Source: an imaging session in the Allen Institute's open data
# A visual cortex that is busiest between pictures

A picture flashed before a mouse ought to excite its primary visual cortex. In this mouse, partway through training on a task with eight photographs, a repeated picture more often did the reverse. While it was on the screen, neurons were on average about a quarter less active than they were in front of a blank grey field. On a third of all repeats, and four in ten when the mouse neither ran nor licked, the whole imaged column fell nearly silent.

Unless the mouse was running, activity was higher in the gaps. One set of cells fired just after the picture vanished, and a much larger set fired shortly before the next was due. These sets were commonest at depths only 35 µm apart. When the picture changed, the silence rarely came, and the column instead rose to nearly twice its level on blank grey.

## The circuit and the experiment

Primary visual cortex receives the eye's signals through the thalamus, chiefly in layer 4. Layers 2 and 3 above it pass them to other cortical areas, and layer 5 below sends them out of the cortex as well. Inhibitory neurons in every layer limit how many cells fire and for how long.

The mouse was a seven-month-old female from the Allen Institute. Its neurons, excitatory and inhibitory alike, made a fast calcium indicator, jGCaMP8s, tethered to ribosomes to keep it in the cell body. A two-photon microscope followed 3,340 cell bodies in a column 400 µm wide, at eight depths from 50 to 310 µm, about 11 times a second. "Activity" here means firing inferred from calcium, which can make silences look deeper than they are. The "resting level" is activity in front of a steady grey screen, shown for five minutes before and after the task, while the mouse was still.

For an hour, a photograph appeared for 250 ms, followed by 500 ms of grey. It repeated a variable number of times and then changed to another. Licking after a change earned water, while licking too early restarted the wait, as happened on 378 of 647 trials. The mouse caught 109 of 233 changes, typically in 0.48 s, and lost much of its interest in the last quarter hour. A short film ended the session.

All measurements below come from this one session. The mechanisms are interpretations, and other work is named where it is used.

## Each flash sets off three volleys in different cells

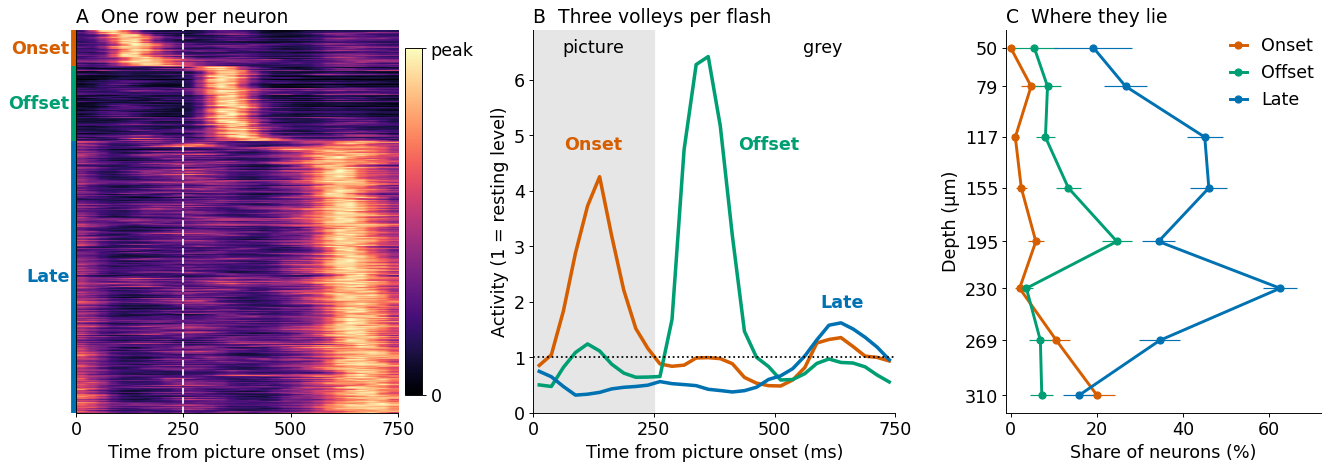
*Responses to repeated pictures in the still mouse. A and B show flashes other than those used to group the cells. Bars in C are 95% intervals.*

Across 2,009 repeats without running or licking, 56% of neurons clearly favoured one of three moments in the cycle.

Onset cells, 6% of all neurons, peaked 130 ms after the picture appeared. Offset cells, 11%, peaked about 105 ms after it disappeared. Late cells, 40%, peaked at 630 ms, when the screen had been blank for 380 ms. Nine in ten cells with a favoured moment thus preferred the gap. The habit was stable: 98% of the cells grouped in the first half hour favoured the same moment in the second.

The first two volleys were sparse and selective. A given picture drove 2.6% of neurons reliably above rest when it appeared, and 4.6% when it vanished. The typical onset cell answered its best picture 5.3 times as strongly as the others. For offset cells the factor was 3.2, and for late cells only 1.6. From a single flash, 190 onset cells identified the picture 96% of the time, 190 offset cells 87%, and 190 late cells 50%, where chance is 12.5%.

The offset volley is therefore a second description of the picture, written by other neurons. It was not a lingering onset response, because an offset cell's preferences at offset were barely related to its weak preferences at onset (median correlation 0.1 to 0.2). One likely source is the familiar pairing of ON and OFF pathways. When a picture gives way to grey, its dark patches brighten and its bright patches dim, so the retina sees something like a photographic negative. Judging from stray screen light, all eight pictures were also somewhat darker than the grey, so overall dimming and brightening may contribute to both the suppression and the offset volley.

## The volleys lie at different depths

Offset cells made up 25% of neurons at 195 µm but only 4% at 230 µm. Over the same short step, late cells rose from 34% to 63%. The contrast held in all four quarters of the field. Onset cells were scarce in the upper planes, just 1% at 117 µm, and reached 20% at 310 µm. The deepest plane was the only one in which average activity during a repeated picture matched or slightly exceeded rest.

Blur from the surrounding tissue does not explain this. Within one plane the three groups had distinct time courses, two to five times the size of the swings in their surroundings, which looked alike for all three. Fewer than 20 pairs of cells looked like one neuron seen in two planes.

The layers can only be guessed. From 117 to 230 µm, cell bodies were small and tightly packed, about 10.5 µm across. At 269 and 310 µm they were sparser and larger, about 12.3 µm. That resembles the passage from layer 4 to layer 5, although the stated depths would normally reach no further than layer 4. If the resemblance is right, offset and late cells may occupy different tiers in or just above the input layer, with different shares of thalamic drive and local inhibition.

## The late volley is mostly resting activity coming back

A burst just before a predictable picture invites the word "anticipation". The late cells suggest something plainer. On steady grey, with nothing to anticipate, they were about twice as active as onset or offset cells. A repeated picture cut their activity to roughly half its resting level. It stayed low through the offset volley and then recovered, averaging about 25% above rest in the last 200 ms of the gap.

The pattern of strong and weak cells in the late volley resembled the pattern at rest (correlation 0.69), about as closely as the two rest periods resembled each other (0.67). The onset and offset volleys resembled it less (0.38 and 0.19). When the flashes finally stopped, late cells spent the next ten seconds at about twice their recent average, although that is a single observation. Overall, the task added no activity: in its first and last ten minutes the column was 7% and 14% less active than during the neighbouring rest.

Late cells were not blind, since most followed the film reproducibly. Nor was their volley pure rest, because the whole population at that moment still revealed the preceding picture 87% of the time, perhaps partly through lingering calcium.

A plausible mechanism is inhibition set off by each edge of the flash, followed by a rebound. In the same task, VIP interneurons are suppressed by familiar pictures, ramp up between them and ramp further when an expected one is omitted (Garrett and colleagues, eLife, 2020). The late cells are far too numerous to be that small class, so suppression by pictures here extends to what must be mostly excitatory neurons. A learned sense of timing remains possible, because the gap never varied and no picture was omitted.

## On single flashes, the whole column often pauses

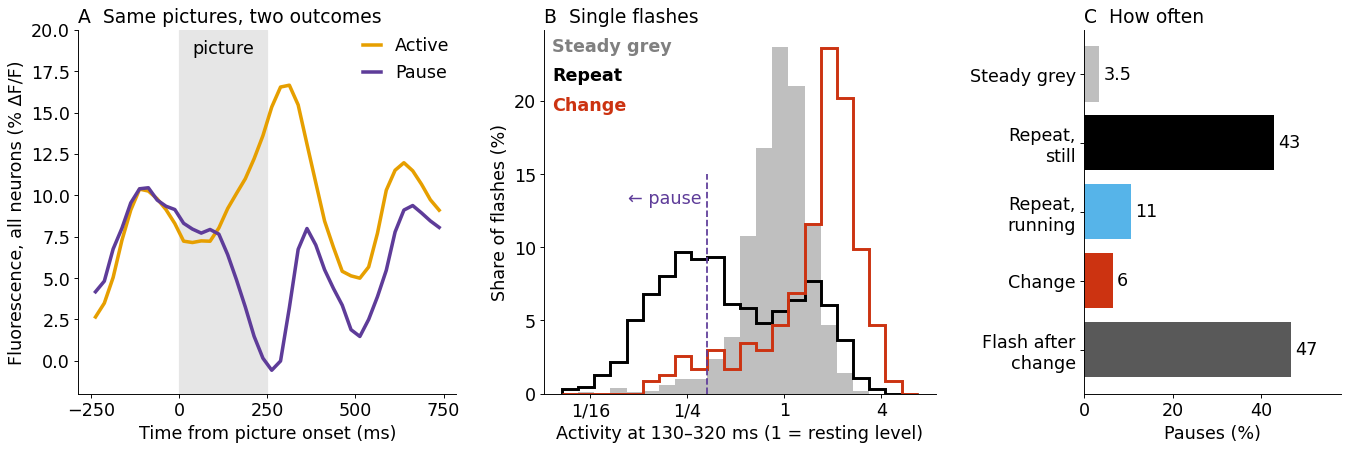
*A pause is a flash on which population activity, 130 to 320 ms after onset, falls below a third of its resting level. An active flash is one on which it exceeds that level. Still repeats exclude those with licking.*

The modest average suppression hides two very different outcomes. On 43% of repeats without running or licking the column paused, with activity bottoming out near a tenth of rest at about 240 ms. On 27% it instead rose above rest. Over all repeats, each outcome made up about a third. Equally deep lulls occupied only 3.5% of comparable moments on steady grey. The exact share depends on where the line is drawn, but the excess does not: with the line at a quarter of rest, the figures were about 31% for still repeats and 2% for grey.

Pauses were collective. Fully 98% of neurons were less active on pause flashes than on active ones, and the upper and lower halves of the column rose and fell together (rank correlation 0.92). Every picture produced pauses, on 34% to 51% of its still repeats. They were just as common when the wheel was motionless, and they were plain in the uncorrected fluorescence.

They did not come in the long runs that spells of drowsiness would produce. A pause followed a pause 43% of the time and followed any other flash 44% of the time, although a weak dependence appeared two flashes later. Yet they were partly foreseeable from which cells were active just before the picture. Pauses came on 62% of the fifth of flashes with the most favourable pattern, and on 23% of the fifth with the least. The state in which a picture finds the network seems to tilt the outcome without fixing it.

A pause did not erase the picture. The early response was weaker, but still identified it on 98% of pause flashes. The offset volley that followed was 1.9 times as large as after an active flash, as if the silence had primed it. The late volley came at the same time and at nearly the same size either way, which suggests that the picture's disappearance resets the circuit.

Other work offers a candidate mechanism. Mouse visual cortex produces a rhythm of about 3 to 7 Hz that reduces visual responses (Einstein and colleagues, Journal of Neuroscience, 2017). It is evoked by familiar stimuli (Gao and colleagues, Journal of Neuroscience, 2021), often arises at stimulus offset, and probably involves the thalamus (Haziza and colleagues, Cell, 2025). The three volleys here were about 250 ms apart, and the pause may be that rhythm's silent phase. This is a guess. The flash schedule itself fits a 4 Hz beat, and at rest the column showed no clear rhythm up to 5 Hz, about the fastest the microscope could follow.

## A change turns suppression into excitation for one flash

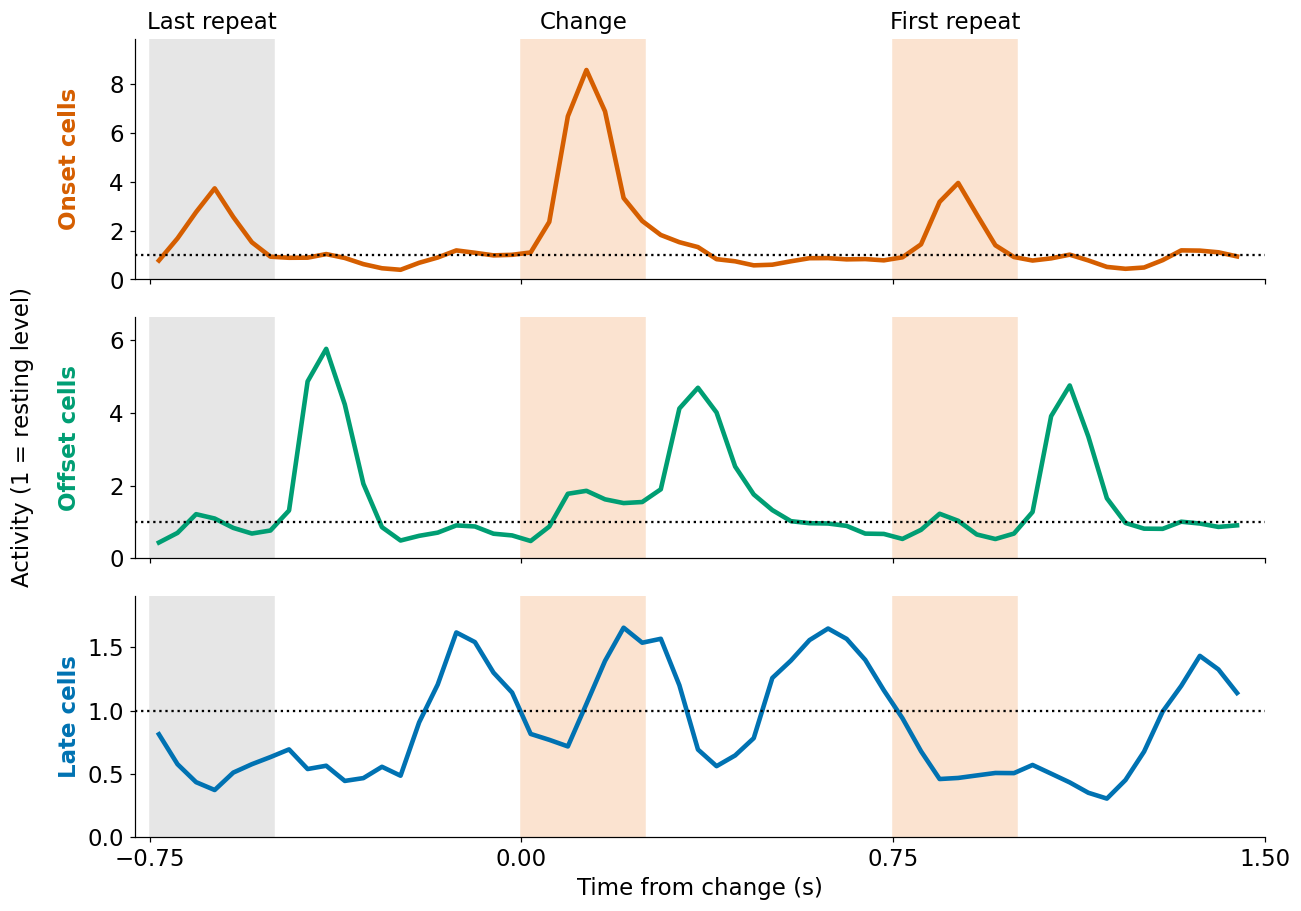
*Average activity around 186 changes in the still mouse. Shading marks the pictures, and dotted lines mark the resting level. The vertical scales differ.*

A changed picture drove onset cells 2.3 times as strongly as the repeat before it (95% interval 2.1 to 2.6). Only 6% of changes produced a pause. Late cells, normally held down during the picture, fired an extra volley at 2.6 times their usual level for that moment. The increase was widespread: 86% of neurons shared in it, and onset cells supplied only 15% of the added activity. It was also more than relief from suppression. Between 130 and 320 ms the column went from 0.8 times rest on the last repeat to 1.8 times on the change, so a mere return to rest would explain only about a quarter of the rise.

One showing undid all this. On the first repeat, 750 ms later, onset cells were back to 1.05 times their pre-change response and pauses were back to 47%. Further repeats brought no steady decline.

Offset cells behaved differently. Their volley after a changed picture was 0.93 times the usual size (interval 0.82 to 1.06). The cortex thus gave two reports of each picture a quarter of a second apart. Only the first was stronger when the picture had changed.

Adaptation was quick to form but slow to fade. On 23 occasions a picture returned only 8 to 14 s after it was last seen, with another picture in between. The population response was then 38% smaller than for 140 other changes that came after similarly short runs (p = 0.0001). The gap remained among missed changes alone, and it had largely closed for absences of 15 to 40 s. The mouse caught 22% of these quick returns, against 46% of the others.

Depressing synapses, which weaken with use and recover with time, have been proposed as the memory for this task (Hu and colleagues, PLoS Computational Biology, 2021). They would explain a trace that is specific to a picture and survives an intervening one. One possibility is that a fresh input is strong enough to keep the local network firing, whereas a depressed input recruits inhibition and lets it collapse. Simple depression does not explain why the offset volley is spared, unless its loss is balanced by the boost that follows pauses.

The hour brought no fatigue. All three volleys were 32% to 57% larger in the last twenty minutes than in the first, though resting activity also rose by a third and the tissue brightened, so part of that growth may be optical. The population's advantage for changes over repeats slipped from 2.8-fold in the first third of changes to about twofold thereafter.

## Running shifts activity into the picture and into deep cells

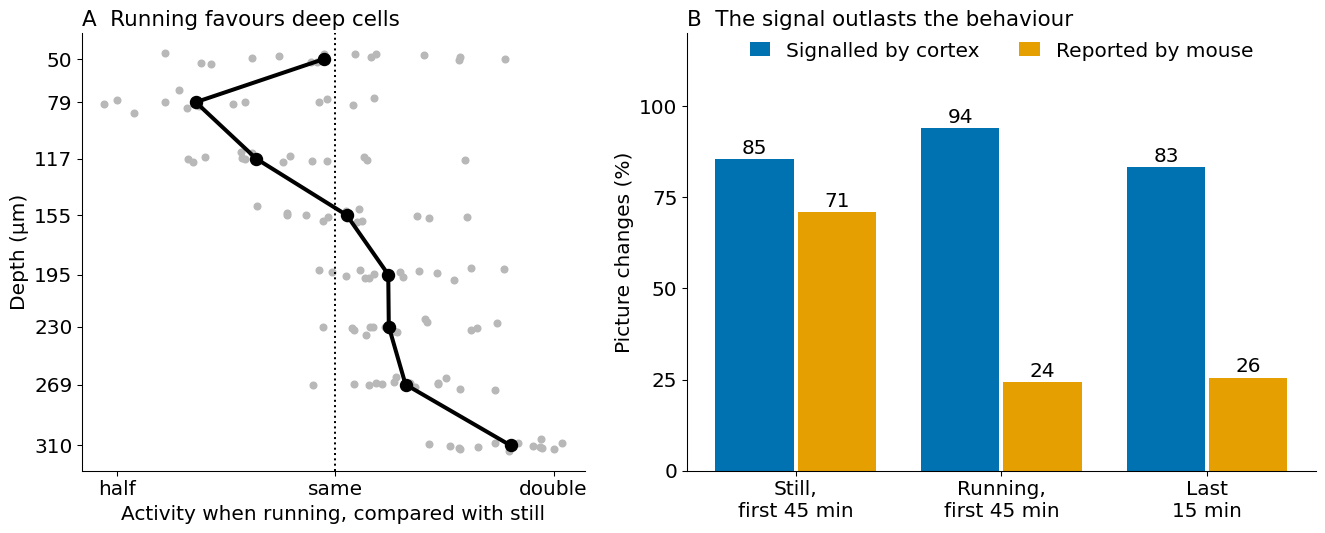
*A: grey dots are 15 running bouts, each compared with nearby still periods, and black marks the median. B: changes recognised from the first 230 ms of population activity, beside those the mouse reported.*

The mouse ran during 13% of flashes, at a gentle 7 cm/s or so. Running cut pauses from 43% of repeats to 11%. It strengthened the onset volley by 47%, with an increase in all 15 bouts, while weakening the offset volley by 21% and the late volley by 17%.

The effect reversed with depth. Neurons at 79 and 117 µm lost 36% and 22% of their activity. Those at 310 µm gained 74%, again in every bout. The few cells at 50 µm showed no consistent change. On steady grey the cells at 117 µm were also suppressed by running, but the deepest cells gained only 4% to 24%. Their large gain therefore seems to need visual input.

Running is known to bring arousal signals such as acetylcholine, and to move the thalamus and cortex away from slow, synchronous firing. That could account for the loss of pauses. The reversal with depth suggests that running also changes the balance of inhibition differently in each layer. Brain movement is an unlikely sole cause, since it would not strengthen one volley while weakening the next.

## The cortex signals changes that the mouse ignores

A simple weighted sum of the neurons' early activity, tested on unseen flashes, recognised 86% of changes and mistook 4% of repeats for changes. It did almost as well on changes the mouse missed (85%) as on those it caught (87%).

During the first 45 minutes, the mouse caught 71% of changes when still but only 8 of 33, or 24%, when running. It was less willing to lick at all while running, as false licks also fell, from 20% of the repeats it was waiting through to 4%. The cortex signalled 94% of those running changes. In the last quarter hour the mouse caught 26% while the cortex still signalled 83%. Success also ranged from 10% to 76% among the eight pictures, and the picture caught least often evoked the largest early population response.

Some evidence does link this cortex to the choice. For a given picture and time in the session, responses were slightly larger on caught changes. More strikingly, while the mouse was engaged, it licked wrongly after 34% of active repeats but only 5% of pauses. The contrast was at least as strong when the wheel had been motionless before the picture. An active repeat may look like a change to the rest of the brain. However, small wheel movements often began during those flashes, ahead of the lick, and allowing for them weakened the link. The extra activity could be a cause of the lick or an early sign of it.

At this stage of training, most misses seem to arise beyond this patch of cortex, in how its signal is read or whether the mouse cares to act. The patch itself marked most changes throughout the hour, with a stronger volley from a few selective cells and a surge above rest in the many cells that a repeated picture holds down.

